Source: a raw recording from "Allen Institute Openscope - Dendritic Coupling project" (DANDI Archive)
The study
Awake head-fixed mice, free to run on a wheel, watch habituated visual sequences and versions that violate their pattern, while a dual-beam two-photon mesoscope records two depths of visual cortex at once. It asks whether coupling between apical dendrites and somata depends on how well input matches predictions.

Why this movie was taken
It is one of many recordings, not chosen for what it shows, and may be uneventful. Male mouse 660986 (Rbp4-Cre;Camk2a-tTA;Ai93, 91 days), posteromedial visual area; GCaMP6f in layer 5 pyramidal neurons brightens as calcium rises with activity. Left panel: nominal depth 12 µm, aimed at apical dendrites. Right: 341 µm, aimed at cell bodies. Contrast is fixed but set separately per panel; bright cells can ghost at the same spot in the other panel. Recorded at 11.2 Hz, motion-corrected and denoised, 3 raw frames averaged per frame: 160 frames, 0 to 42.55 s. No scale. Movies: 'Touch of Evil' reversed then forward 0.8-9.8 s, forward 10.8-19.8 s; 'worms' reversed 20.8-29.8 s; 'flower' forward then reversed 30.8-39.8 s; 'Touch of Evil' forward then reversed from 40.8 s, cut by the clip's end. Blank screen between. Running speed 0-2 cm/s.

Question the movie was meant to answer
How does calcium activity in each plane vary over time, and does it relate to the movies, playback direction or the other plane?

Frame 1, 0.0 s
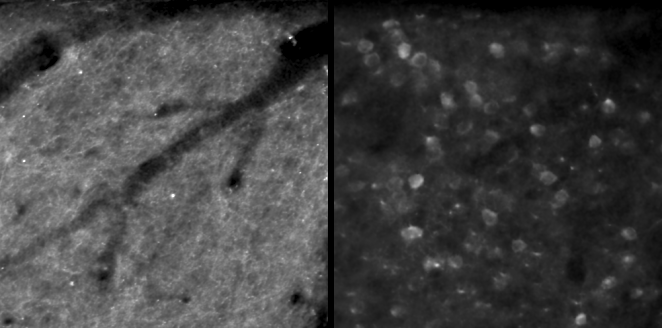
Layer 5 pyramidal neurons are seen here at two levels. Their apical tufts weave a dense felt of fine GCaMP6f-filled processes just beneath the pia, and somata lie scattered in the deeper plane. Unlabelled, light-absorbing blood vessels cut dark branches through the tuft layer, with dark spots probably marking where some dive into cortex.

From other work, the soma receives mainly basal and perisomatic input and fires the output spikes, while the tuft collects long-range feedback and local layer 1 input. Back-propagating spikes and dendritic calcium spikes couple the two compartments, and inhibition can uncouple them. The experiment asks whether that coupling shifts when familiar movies run backward and violate expectation.

The screen is still blank, under a second before the first reversed clip. Several somata are dim rings, as expected when the indicator is kept out of the nucleus. A few, such as the bright filled cell and the larger one below it in the close-up, glow throughout. They may be active, or may simply express more indicator or have it in the nucleus; one frame cannot separate these. The tuft layer is evenly lit with scattered bright puncta, showing no obvious single active branch. This frame is therefore the reference for later changes.

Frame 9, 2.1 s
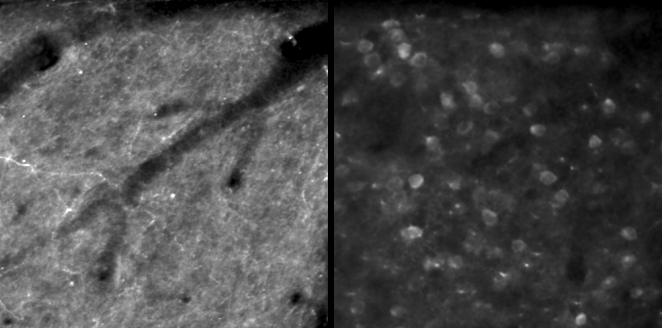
Several layer 5 apical tuft branches have just taken in calcium, about 1.3 s into the reversed clip. Before any branch stands out, the diffuse glow of the tuft felt and of the deeper plane climbs gradually from about 1 s, by roughly 10% at 1.9 s, so many fine processes become slightly more active together after the movie starts. By 2.1 s, one movie frame later, a long branch reaching the vessel fork shines along its visible length, with shorter segments elsewhere. This near-simultaneous rise suggests a regenerative event, such as a dendritic calcium spike or back-propagating burst, rather than input at a single spine. The segments may belong to one or a few tufts, since their connections lie outside this plane.

In the deeper plane, a soma near the centre-left and a few small spots brighten in the same frame. The spots are probably apical dendrites crossing the plane. This timing fits coupled tuft and soma activity, but no branch can be traced to its cell body.

The persistently bright somata barely change, favouring high baseline fluorescence over transient firing. The diffuse rise is a candidate onset response, whereas the later branch event need not be one, and a single clip cannot show a direction effect.

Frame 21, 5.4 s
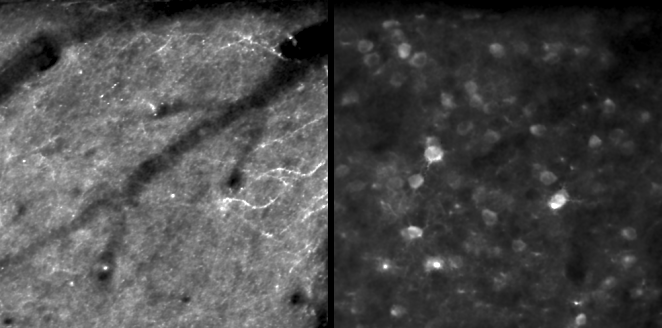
The layer 5 network fires as brief, scattered events, with different neurons taking turns. The earlier tuft event spreads to more branches by 2.4 s, fades from 2.7 s and is nearly gone by 3.2 s, as expected when calcium is cleared after a short burst. Somata then act singly: one near the right edge at 3.7 s, and the lower of the two persistently bright cells from 4.5 s. That cell's clear rise and fall corrects my earlier reading: it has high baseline fluorescence but also fires.

Both somata brighten without matching tuft branches, perhaps because their tufts lie elsewhere or the events stayed near the soma. By 5.1 s many branches on the right side of the tuft layer fill with calcium as at least three somata flare, and all are stronger at 5.4 s. This suggests coupling or shared input; compact tuft glows matching somata are ghosts. If playback switches direction midway, near 5.3 s, the burst was already under way before it, so the switch is not its likely trigger.

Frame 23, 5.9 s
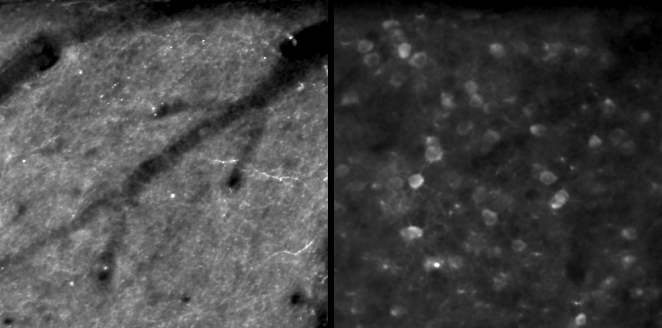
The burst that filled many right-side tuft branches is ending, and a second, smaller tuft event starts as it fades. Most of the branches lit at 5.4 s have dimmed by 5.6 s and are nearly gone by 5.9 s. By 5.6 s, though, two other sets of branches have filled with calcium: one beside the dark spot of a probable diving vessel, the other nearer the right edge. Both stay bright at 5.9 s. Rising while their neighbours decay, they probably belong to at least one other neuron, so the tufts are not simply sharing one synchronous input.

In the deeper plane, the two brightest flaring somata also dim. One compact spot, probably an apical trunk in cross-section, fades alongside the first tuft event, which fits coupled activity along the trunk, though no branch is traced to a soma. A brighter spot beside it loses only about a third of its signal, so it follows that event less well. One soma below the upper flaring cell brightens modestly by 5.9 s, but nothing ties it to the new branches.

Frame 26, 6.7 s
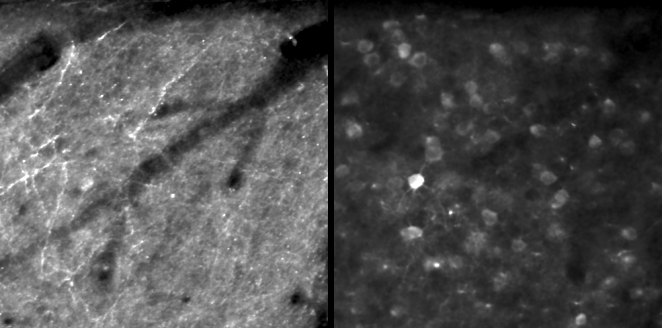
Two activity patterns occur in sequence. First, the upper of the two persistently bright layer 5 neurons fires strongly. Its soma flares by 6.2 s, and calcium lights its proximal dendrites through 6.4 s, probably as a burst of spikes invades them. The tuft branches in view stay quiet, and the older right-side ones fade; the round glow in the tuft layer is this soma's ghost. Its tuft may lie outside the view, or the calcium may have stayed near the soma.

Then, between 6.4 and 6.7 s, a wide set of left-side tuft branches fills within one movie frame, as the soma's fine dendrites dim. Such breadth and synchrony suggest a regenerative event in one or several tufts. A compact deep spot, probably a trunk in cross-section, and a soma near the left edge brighten with it, making them better candidate partners than the earlier-firing neuron, though no connection is traced. Nothing here ties either event to the movie.

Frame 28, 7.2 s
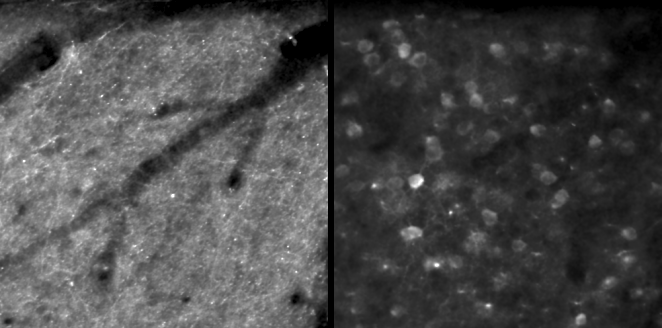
The left-side tuft event is ending, with its calcium clearing almost in step across the branches. They stay lit at 7.0 s, when a few more segments near the vessel fork also brighten, but by 7.2 s only faint traces remain. This shared fall suggests one brief regenerative event, or several overlapping ones, rather than separately driven branches. Thin dendrites have a high surface-to-volume ratio and generally clear calcium quickly. The upper flaring soma dims more gradually, consistent with slower clearance in a large cell body or some continued firing.

In the deeper plane, the candidate soma near the left edge and the compact spot proposed as a trunk both peak at 7.0 s and fade together at 7.2 s, a little behind the branches. Both remain plausible partners, and timing cannot choose between them. New compact spots light up near the bottom by 7.0 s and left of the flaring soma at 7.2 s. They are probably dendrites of other neurons, and no new tuft event of matching size appears in view. This large event falls in the first stretch when the wheel moves, averaging 1 cm/s from about 6.4 s, so a change in body state may have contributed. The movie is still playing, so this decay offers no evidence of a direction effect.

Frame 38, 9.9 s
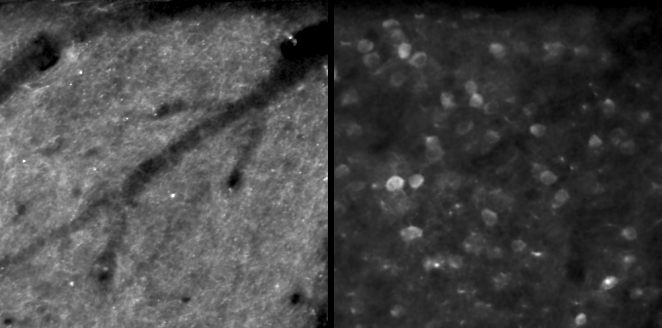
Layer 5 activity passes through one more strong burst, then goes quiet in the tufts before the clip ends at 9.8 s. From 7.5 s an upper-middle soma flares with a process leaving it, probably a proximal dendrite filled by a spike burst; the round glow in the tuft layer is its ghost. A smaller neighbour flares alongside by 7.8 s.

Tuft branches beside the upper-left vessel rise in the same frame as that soma and peak at 7.8-8.0 s, which makes them its best candidate tuft. A second set, spanning the right side and a branch above the main vessel, is clear by 8.0 s, peaks near 8.3 s and partly reuses right-side branches lit at 5.4 s, so one of those tufts probably fired again. This staggering suggests at least two regenerative events, possibly in different neurons. Both sets are almost dark by 9.1 s, while the soma takes until about 9.9 s to settle, again showing slower somatic decay. The overlap in time allows coupling but does not prove it.

A dim, ring-like soma beside the upper persistently bright cell and another at lower right brighten by 9.6 s without matching tuft activity. Their rise begins just before movie offset, so it is not an offset response. Once the screen blanks, both cells dim and the diffuse glow of both planes falls by more than a tenth, as if shared drive has been withdrawn.

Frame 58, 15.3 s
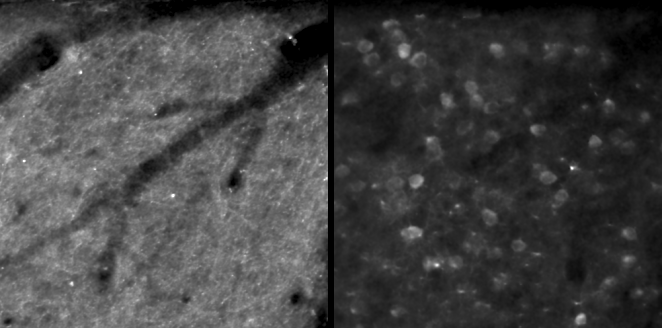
Layer 5 neurons fall quiet on the blank screen, then recover gradually as the forward clip begins at 10.8 s. The two somata that brightened around offset are dim by 10.7 s, so each event was brief. No single branch or soma responds strongly at the clip's start, but the diffuse glow of both planes climbs by 10-14% over the next 1.5 s, much as it did after the first, reversed clip began. Many weakly active processes probably share this visual drive, although the two planes' glow may partly mix through crosstalk.

By 12.6 s, right-side tuft branches begin to fill with calcium: one above the main vessel, others near the diving vessel. They are brightest at 12.8-13.1 s, joined by branches near the vessel fork, and nearly dark by 13.6 s. Their shared rise and fall suggests regenerative activity in one or several tufts. They are not the branches lit at 8.3 s, so a different tuft has taken its turn.

In the deeper plane, a lower-right soma flares at 12.6 s but is dim by 13.4 s, while a compact spot, probably a dendrite, peaks near the bottom at 13.1 s. The spot follows the tuft's time course better, but no connection is traced. Another spot lights at 15.0-15.3 s without clear tuft activity. One event during forward playback cannot establish direction selectivity.

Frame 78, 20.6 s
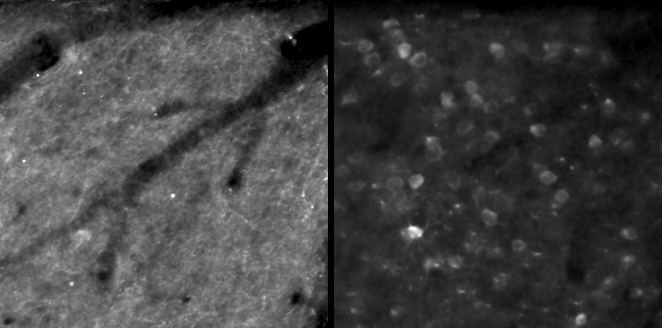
Layer 5 activity picks up late in the forward clip, with two tuft events followed by repeated firing in one neuron. By 17.1 s, calcium fills branches beside the upper-left vessel, above the main vessel and on the right side, while a soma near the upper left edge and another to its right flare. By 17.9 s those branches have dimmed, and two others are bright: a long one near the top and a curved one below the diving vessel. This again suggests separate regenerative events. A compact upper-right spot, probably a dendrite, follows the second set closely, but no connection is traced.

The lower persistently bright neuron also flares weakly at 17.9 s, dims by 18.5 s, then fires far more strongly from 19.0 s with its proximal dendrites lit, so it probably fires at least two bursts. The second comes without broad tuft activity in view; the tuft-layer glow is its ghost. It peaks at 19.3 s, half a second before movie offset, so it is not an offset response. The soma is still dimming on the blank screen at 20.6 s. The diffuse glow of both planes slips by only about 3% in this blank, less than after the first clip.

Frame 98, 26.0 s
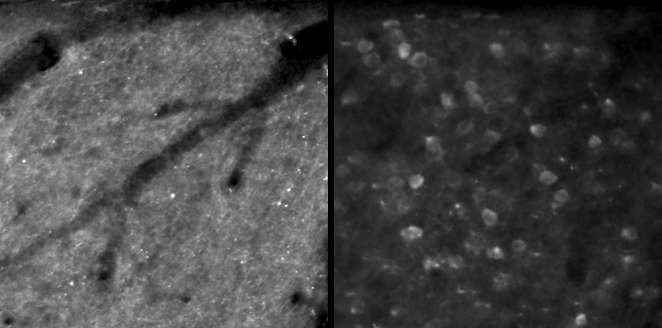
Layer 5 firing continues in single neurons after the reversed 'worms' clip starts at 20.8 s, with no broad tuft event. The diffuse glow of both planes rises by about 6% in the first 1.5 s, a weaker version of the rise after the earlier clip starts. The lower persistently bright neuron finishes its burst, its soma settling by about 21.7 s. Just below it, another neuron rises from 21.9 s and peaks at 22.5 s with short proximal dendrites lit, then is nearly back to baseline by 23.3 s, as expected after a brief spike burst. An upper-right soma brightens alongside it, and a lower-centre soma peaks at 25.7 s and is already fading at 26.0 s.

A few faint tuft branches below the diving vessel and near the right edge are fading early on. From about 22.5 s isolated puncta emerge instead, especially on the right, and brighten about fivefold by 25 s. The fibrous texture keeps its strength and older puncta stay constant. That pattern fits sustained local calcium in spines, boutons or dendritic beads better than a depth shift, though a small shift is not excluded. Somatic bursts can therefore occur without visible tuft recruitment, though tufts may lie out of view. No discrete soma or branch event is locked to the clip's onset.

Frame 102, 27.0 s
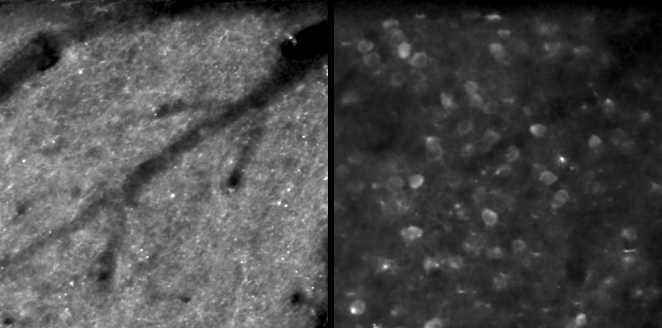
A small group of layer 5 neurons becomes active within about half a second, and the first tuft branches begin to join. The lower-centre soma seen fading at 26.0 s is dim by 26.5 s, so its event was brief. A small soma near the top edge rises by 26.5 s. At 26.8 s two compact deep spots, probably dendrites, light up together with a soma at lower left. That soma is brighter still at 27.0 s, joined more faintly by a ring-like soma near the centre, while the lower-left spot is already fading. The different decays suggest separate compartments or cells sharing input, rather than one cell filling.

In the tuft layer, calcium is entering two branches near the bottom by 27.0 s, and a few fine branches above the main vessel stand out slightly. These are early dendritic events, still too weak to pair with any soma. The isolated puncta hold the brightness they gained since 22.5 s, so whatever raised them is sustained rather than a brief burst. The mouse has begun to move slightly, averaging 1 cm/s from about 25.5 s, so body state may be adding drive. The reversed clip is mid-play, so nothing links this cluster to its direction.

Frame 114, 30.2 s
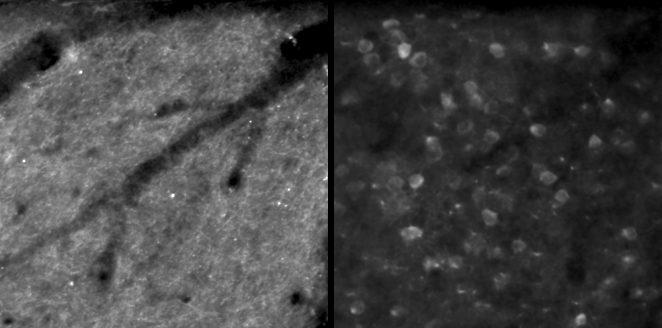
Late in the reversed 'worms' clip, layer 5 activity builds into a staggered cluster of bursts, then stops abruptly at movie offset. Two lower tuft branches peak first, at 27.3 s. By 27.6 s right-side branches and a forked branch in the upper left are filling, and both are brightest at 27.8 s. The right-side set fades sooner, while the fork is still strong at 28.1 s and nearly dark by 28.6 s, suggesting separate regenerative events.

The somata also take turns: two central cells and one at upper left flare at 27.6 s, then an upper-left group and an upper-right pair from 27.8 s. From 28.4 s a lower-left soma flares again as nearby tuft segments light, a plausible but untraced pairing; the round tuft glows are ghosts. Two neighbouring bodies brighten briefly at 29.4-29.7 s. By 30.2 s, on the blank screen, both planes are quiet, and the diffuse glow has dropped by about a tenth within half a second of offset. That speed suggests withdrawal of a shared visual drive rather than bursts simply running down.

The cluster coincides with the fastest wheel movement so far (mean 2 cm/s), so movement or arousal may have amplified it. Many tuft puncta have also faded, while the fibrous texture beneath them has hardly altered.

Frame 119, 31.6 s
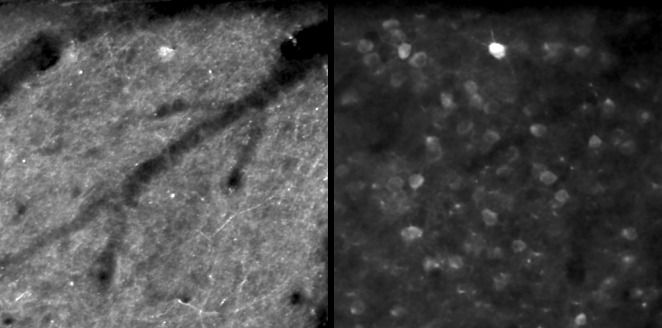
The flower clip, starting at 30.8 s, is closely followed by the clearest joint tuft-and-soma activation so far. Both planes are quiet at 30.8 s. By 31.0 s one upper-middle soma brightens while calcium enters long tuft branches below the diving vessel, near the right edge and along the bottom, plus one beside the upper-left vessel. All peak at 31.3 s, when the soma's proximal dendrites are also lit, probably by a spike burst. The branches have largely dimmed by 31.6 s, whereas the soma remains very bright, again showing slower somatic decay.

The shared onset fits back-propagation with dendritic calcium spikes, or common input. Frame averaging hides which compartment led, and the branches are too widely spread to assign to this one cell. The round tuft glow is its ghost.

Nearly all other somata stay flat, so the burst is selective. The diffuse glow of both planes also rises, by about a tenth, as it has after each earlier clip start, so a weak population onset response recurs. The burst itself does not, because no earlier start drew a comparable discrete event this soon. By 31.6 s a separate lower-left branch segment lights, suggesting a new dendritic event.

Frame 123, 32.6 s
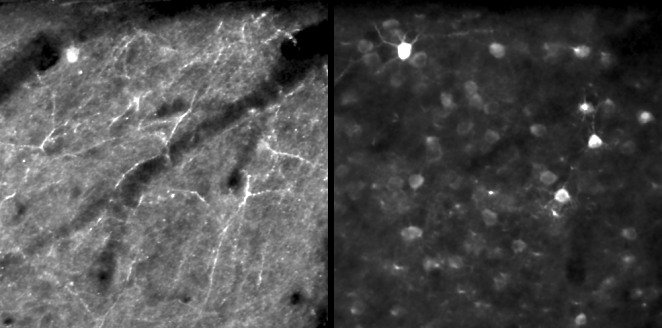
Layer 5 neurons now enter the broadest joint activation so far, about 1.8 s into the flower clip, and it builds in steps. As the first soma decays, one near the right edge fires by 31.8 s, peaks around 32.1-32.4 s and is dimming by 32.6 s; the glow at its matching tuft position is probably its ghost. A few upper-right tuft branches fill by 32.1 s. By 32.4 s calcium enters branches above the main vessel and around the diving vessel, and by 32.6 s tufts light across both sides.

Most somata join last in the sampled frames. A small body and two compact spots, probably dendrites, rise by 32.4 s, whereas a triangular soma, a ring-like one and an upper-left cell flare strongly only by 32.6 s, with proximal dendrites filled, probably by spike bursts. Tuft-first drive is possible, but the early branches may belong to other neurons. The spread suggests shared input recruiting several cells. Its lag argues against a simple onset response.

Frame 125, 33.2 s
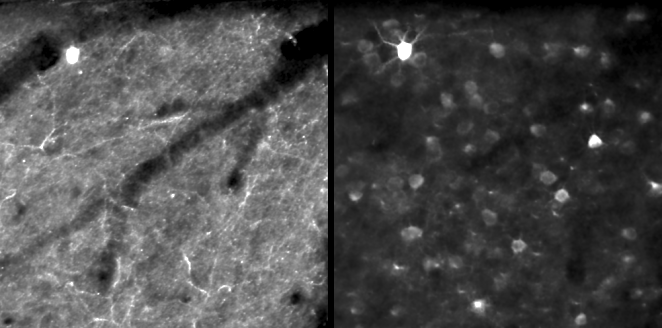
The broad layer 5 activation is breaking up into separate events rather than ending in one step. Around the diving vessel, many tuft branches stay lit at 32.9 s and have largely dimmed by 33.2 s. Just above the main vessel, a branch reaching the vessel edge fades by 32.9 s while one running away to the left, apparently touching it, brightens and outlasts it. The left-side fork also peaks at 32.9 s. Such different time courses side by side suggest crossing branches of different neurons, or branch-specific activity within one tuft. By 33.2 s new branches fill near the bottom.

The somata also hand over. The ring-like one and small upper-right body dim, whereas the triangular and upper-left cells stay bright, from slower clearance or continued firing. A compact body near the bottom lights at 32.9 s, followed by a lower-centre soma with short dendrites and a right-edge body at 33.2 s. They overlap with the new branches, but no connection is traced. This staggering favours successive recruitment over one shared trigger.

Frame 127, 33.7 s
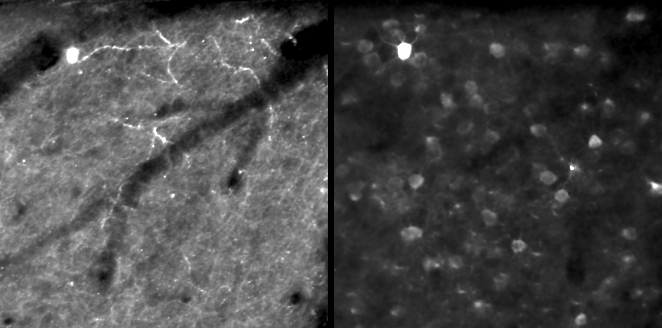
A new regenerative event sweeps through tufts around the upper part of the main vessel as the previous set shuts down. By 33.5 s calcium enters a long branch near the top, a forked segment just above the main vessel and several upper-right branches. All are brighter by 33.7 s, while the lower branches, still lit at 33.5 s, have nearly cleared. This shared rise suggests one widely spread tuft, or several driven together.

In the deeper plane, a compact spot right of centre appears by 33.5 s and strengthens by 33.7 s, with fine processes radiating from it. It probably marks an apical trunk giving off oblique dendrites, making it the best candidate partner for the new tuft event, though no connection is traced. The compact body near the bottom instead fades with the lower branches.

The upper-left soma is losing its dendritic signal, so it is a poor match. The long branch seems to meet its glow in the tuft layer, but that glow is a ghost. The hand-over extends the successive recruitment.

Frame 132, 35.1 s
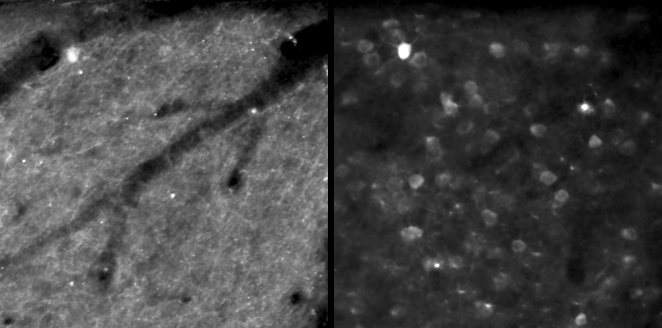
The tuft event around the upper main vessel ends quickly, and its candidate trunk fades shortly after it. The branches have lost half their calcium by 34.0 s and are almost dark by 34.3 s. The compact deep spot, still clear at 34.0 s, has halved by 34.3 s along with its radiating processes, a lag expected if a thicker trunk clears calcium more slowly than thin tuft branches. A shared rise and an orderly fall keep the pairing plausible, but a right-edge body and a small upper-right one fade over the same period, so several coactive cells remain possible. The upper-left soma stays very bright to 35.1 s after its dendrites darken; its signal exceeds the display range here, so its true decay, and whether it is still firing, cannot be read.

New activity is then confined to the deeper plane. An upper-middle soma brightens by 34.5-34.8 s and is fading by 35.1 s. By 34.8 s a compact upper-right body or trunk lights with short fine processes, as does a spot near the bottom; both are brightest at 35.1 s. The new glow beside the main vessel matches the upper-right structure and is probably its ghost, so no tuft recruitment is evident. If playback reverses midway, near 35.3 s, this activity precedes the switch.

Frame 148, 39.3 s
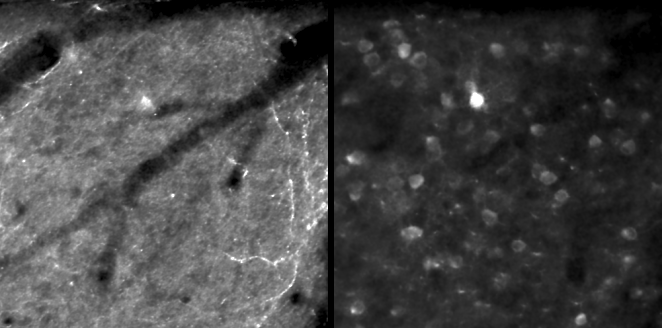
Layer 5 activity becomes sparse after the probable mid-clip switch near 35.3 s, then broadens again late in reversed playback. The upper-right deep structure has faded by 35.9 s, and its tuft-layer glow vanishes with it, supporting a ghost. Tuft events in between are small: a right-edge branch peaks at 36.1 s, beaded segments light at lower right by 36.4 s, and thin right-side branches peak at 37.7 s.

At 37.2 s a neuron right of centre flares with a thin process, alongside a weaker lower-centre soma, and is nearly at baseline by 38.0 s. The upper-left soma, above the display range since 32.6 s, comes back into range near 36.4 s and then fades within about 1.5 s. That is only slightly slower than other burst-firing cells, so its long glow probably reflects a very large calcium load or prolonged firing more than unusual clearance.

From 38.8 s the upper-middle soma that burst at 7.5-8.6 s fires again, together with the same branch beside the upper-left vessel. This branch accompanies both of the soma's large bursts and lights strongly at no other time, so it is the best candidate tuft for that cell. By 39.1-39.3 s calcium also fills long, beaded branches on the right and a curved one below, which differ from those of the first burst and probably belong to other neurons. Left-edge and lower-left bodies brighten by 39.3 s. Soma and branch rise in the same frame, so which led is unresolved. Coming 3.5 s after the presumed switch and before offset, this is not an immediate response to either.

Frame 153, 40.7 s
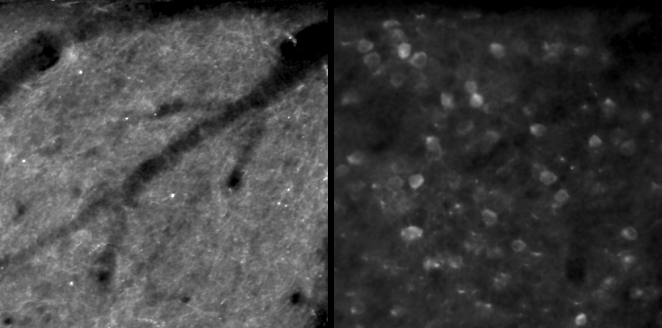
The layer 5 tufts shut down quickly around the flower clip's end at 39.8 s, and both planes are comparatively quiet by 40.7 s, just before the next clip. The long right-side branches lose half their calcium by 39.6 s and are nearly dark by 39.9 s, a shared fall that begins before offset and fits the end of a brief regenerative event. The upper-middle soma fades more slowly, and its tuft-layer ghost fades with it. The left-edge soma instead brightens further at 39.6-39.9 s, as the branches clear, then dims by 40.4 s, making it a weaker match for them.

A smaller event appears at 39.9 s: a curled branch below the main vessel and thin lower-left branches fill, while a compact deep spot near the bottom, probably a dendrite, lights. All are weak by 40.4 s. They coincide with offset, but other offsets lacked this pattern. What the offsets do share is a fall in diffuse glow: after this one the tuft layer loses about 10% and the deeper plane about 5%, suggesting that the population's visual drive has been removed. A few right-side puncta outlast the neighbouring branches. They are among the puncta that brightened at 24-28 s, and their return beside active branches favours local calcium in spines, boutons or beads.

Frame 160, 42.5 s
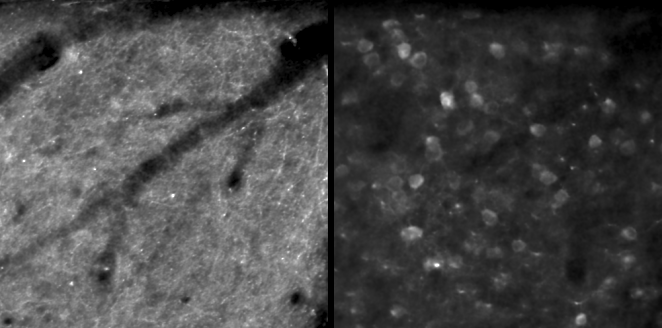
One layer 5 neuron bursts soon after the forward 'Touch of Evil' clip starts at 40.8 s, as the wider population brightens slowly and a separate tuft event begins at the recording's end. Both planes stay quiet through 41.2 s. From 41.5 s, about 0.7 s into the clip, an upper-middle soma flares, peaks at 41.7 s, then dims steadily through 42.5 s, as expected when calcium clears after a spike burst. The compact glow in the tuft layer fades with it and is its ghost. A thin process near the right edge also lights at 41.7 s and is fading by 42.3 s, so it probably belongs to another cell. Meanwhile the diffuse glow of both planes climbs by about 15% between 41.2 and 42.5 s, a slow rise that has followed the start of all five clips.

At 42.5 s calcium enters long right-side tuft branches while a compact deep spot near the bottom, probably a dendrite or trunk, brightens. This fits coupling or shared input, but no connection is traced; the glow inside the lower-left vessel is the spot's ghost.

Somatic bursts without visible tuft activity and joint events both recur across this recording. The diffuse signal of both planes follows clip starts and ends, whereas individual bursts do not do so consistently, and too few clips were shown to test playback direction.

